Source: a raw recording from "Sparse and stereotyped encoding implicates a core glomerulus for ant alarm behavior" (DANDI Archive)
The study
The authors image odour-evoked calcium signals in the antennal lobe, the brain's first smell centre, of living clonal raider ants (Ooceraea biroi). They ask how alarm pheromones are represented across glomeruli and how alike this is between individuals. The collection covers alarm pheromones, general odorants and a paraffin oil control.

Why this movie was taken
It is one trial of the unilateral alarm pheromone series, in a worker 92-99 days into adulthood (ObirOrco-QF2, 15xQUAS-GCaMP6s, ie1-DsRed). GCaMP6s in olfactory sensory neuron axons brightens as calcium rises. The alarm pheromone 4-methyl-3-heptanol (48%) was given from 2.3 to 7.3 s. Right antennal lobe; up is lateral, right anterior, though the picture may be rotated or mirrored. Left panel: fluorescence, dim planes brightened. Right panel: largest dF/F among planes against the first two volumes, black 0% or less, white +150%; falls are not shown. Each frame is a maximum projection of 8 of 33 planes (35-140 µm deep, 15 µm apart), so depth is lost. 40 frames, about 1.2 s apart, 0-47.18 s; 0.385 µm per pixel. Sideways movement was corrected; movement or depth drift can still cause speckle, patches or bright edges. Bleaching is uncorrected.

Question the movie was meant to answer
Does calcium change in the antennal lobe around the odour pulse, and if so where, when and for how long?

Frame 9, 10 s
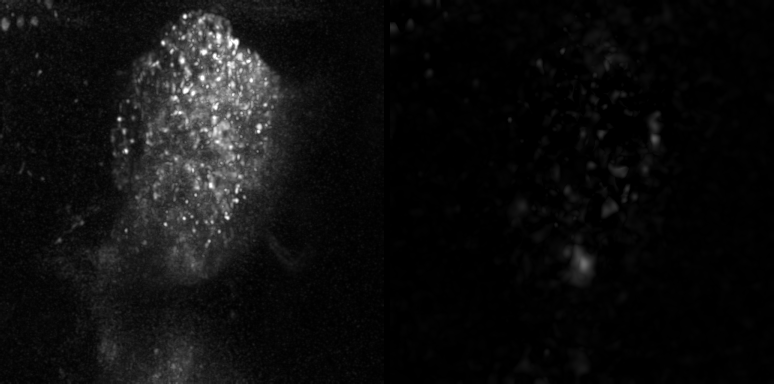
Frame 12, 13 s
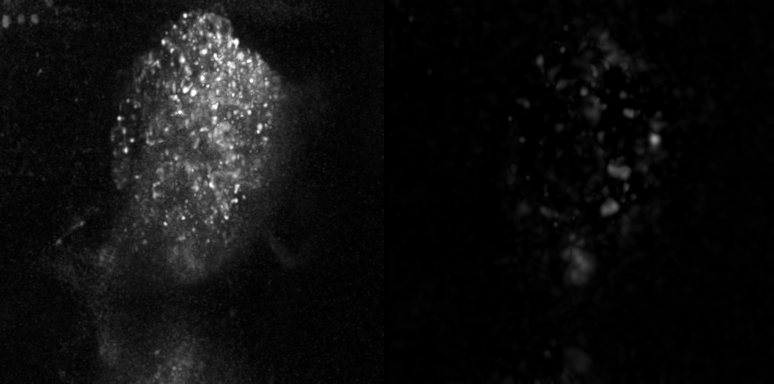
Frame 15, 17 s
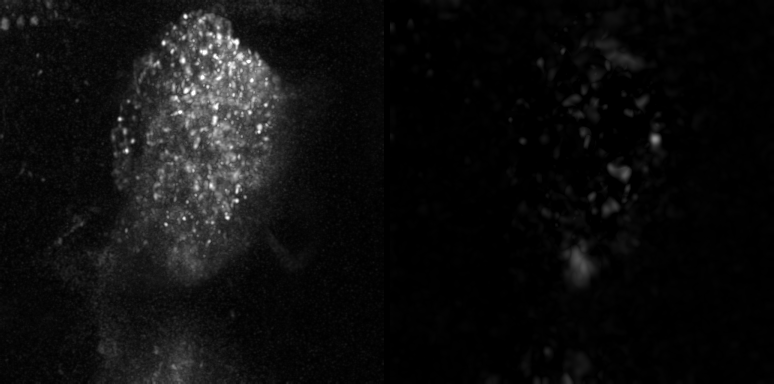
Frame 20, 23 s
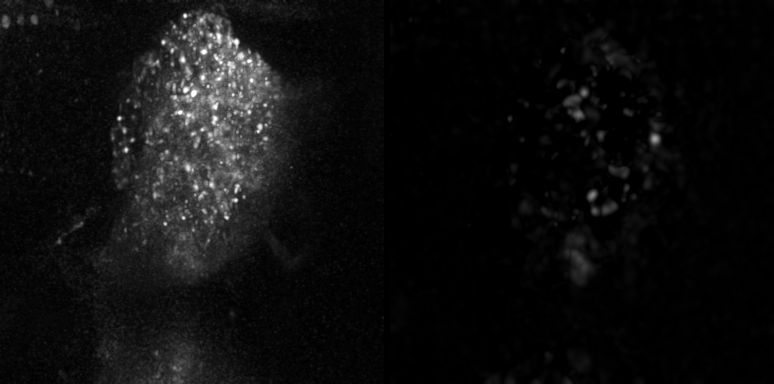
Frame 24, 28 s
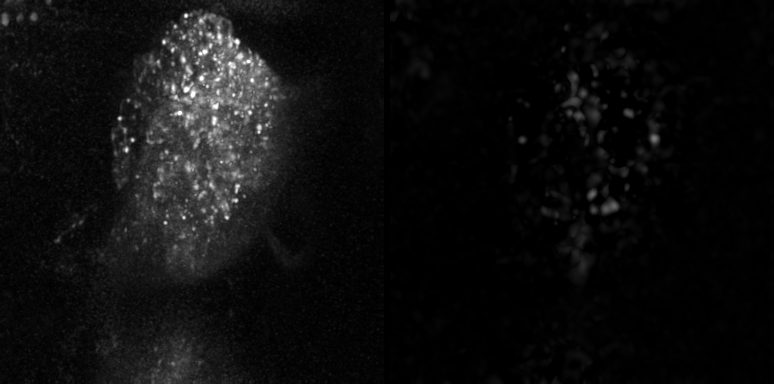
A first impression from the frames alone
Sensory input at the medial end begins as the pulse ends and lasts about 20 s. Seen: the dF/F patch is faint at 8 s, near mid-scale by 10 s, holds until about 18 s, then declines gradually in place to near baseline by about 31 s. Raw fluorescence brightens at the same site. Known: GCaMP6s alone decays within a few seconds, and alarm pheromones activate few glomeruli in this ant. From the earlier notes: the site repeats in this ant's other 4-methyl-3-heptanol trial but not with 4-methyl-3-heptanone. Inference: axons with an alcohol-preferring receptor respond, and lingering odour or prolonged firing stretches the response. Because the clear rise comes after the valve closes, a true offset response is a real alternative to slow delivery.

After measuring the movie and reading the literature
Slow alarm-odour response in an ant's antennal lobe
In one ant, a spot at the inner end of the first smell centre brightened about five seconds after the alarm-odour valve opened and stayed bright for about 20 seconds, in both trials with that odour but not in one trial with a sister odour; slow odour arrival and clearance is the likeliest cause but was not tested.

What could not be tested comes first: there was no paraffin oil trial, no measured odour arrival, no other pulse length and no single-plane data. The cause of the timing is therefore inferred, and everything about this site comes from one ant.

Seen: in 2 of 2 heptanol trials in this ant, receptor axons at the medial end of the lobe brighten in a glomerulus-sized area. In the main movie dF/F is near zero to 7.3 s, 28% by 9.7 s, holds to about 18 s and is near baseline by 31 s. Raw light rises by about half while the surrounding ring stays flat. The ring-corrected rise of 55% far exceeds the 17% maximum of 63 control positions, and the site reads -1% in the one heptanone trial, where other glomeruli respond strongly. No texture or position step accompanies onset. Projection cannot easily create a repeatable raw brightening, though a change between planes cannot be ruled out. Two other ants given heptanol show no convincing counterpart.

Timing: onset is robust to region size, at 7.8 s and 7.6 s for 20% of peak, and a small rise is already present before or at 7.3 s. The metadata allow a pulse of 3-8 s. 'Begins as the pulse ends' therefore describes the picture, but an offset response does not follow. Of 20 clean sites across four heptanol movies, 15 start at or after 7.3 s, and the same laboratory takes frames 1-5 as baseline because responses are typically not yet detected. Slow build-up of the odour is the simplest account.

Evidence against that account: in the same ant, 7 of 9 clean ketone sites and 3 of 5 clean sites in the heptanol repeat start before 7.3 s. One fixed delay cannot explain this; different odours or sensitivities must build up at different rates, or the receptors differ. The earliest repeat sites are weak in raw light. A delayed or odour-off signal remains possible, at about one in ten.

Duration: long tails are common across sites and ants. The repeat's displayed signal is shorter, with heavy light loss; correcting with the ring lengthens it, but that correction is imperfect.

Nearest known: PMC11265976, opened, states that PGa responds to the alcohol and not the ketone and, by caption, plots time courses including 90-day-old ants. Whether this patch is PGa is unknown, and the source paper could not be read. Responses of 40-90 s to 5 s odours are published for fly receptor axons. What is left as new is small: the timing of one unidentified site in one animal.

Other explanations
1. True offset response, 8%. For: clear rise near or after nominal closure; earlier sites in the same ant (above). Against: start at or before closure in both trials; the metadata allow closure at 8 s; late onsets are common for this odour. Not excluded.
2. Receptor-specific slow activation or slow termination, or calcium-store release, as the main cause of the timing, 20%. For: early ketone sites in the same ant; known in flies. Against: nothing decisive; needs odour measurement.
3. Movement or depth drift, 3%. Against: flat ring, no texture step, same place and latency in two trials. Lost depth prevents a full test.
4. Spontaneous activity, under 2%: latency agrees within 0.3 s in two trials, though only two.

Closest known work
Nearest, PMC11265976 (opened: Methods, captions, passages): same species, line, odours and methods; PGa responds to the alcohol and not the ketone, and the analysis windows are late and long. Different ages; no latency discussion in what I read. Left as new: only the per-site timing in one ant, with this patch's identity unknown.
PMC3226658 (opened, passages): fly receptor axons, 5 s odours, calcium responses of about 40-90 s for first applications, with a slightly delayed store-dependent part. Different animal, probe, odours.
PMC2841603 (opened, passages): Camponotus projection neurons; some responses peak after a 1 s odour ends (1-nonanol) and decay over seconds. Different cells, far shorter lag.
PMC4735300 (opened, passages): odorant- and receptor-specific prolonged firing in fly receptor neurons; precedent for rival 2.
PMC10102049 (abstract only): cockroach ON and OFF neurons; precedent for rival 1.
PMC6581506 (abstract only): sustained calcium in fly receptor axons.

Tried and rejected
My first statement that most sites in both other heptanol ants start at 7.5-8.8 s was too broad: in one ant only 4 of 14 unfiltered sites did, and in the other many onsets coincide with a texture drop at 7-8.5 s (0.69-0.71), leaving 3 clean sites. Replaced by the filtered counts. Drift and noise as causes: not supported. Matching left-lobe response at the bottom edge: dF/F up to 9% but raw light flat, not claimed. Homologous medial patch in other ants: not shown. Sites with a jump at 2.4 s coincide with texture loss and are treated as movement.
Processing: a maximum over planes and a two-volume baseline can exaggerate speckle and hide plane switches, but the patch also brightens in the fluorescence panel, in 2 of 2 trials. That panel is also a projection, so depth remains untested. No averaging over time was used in the movie.

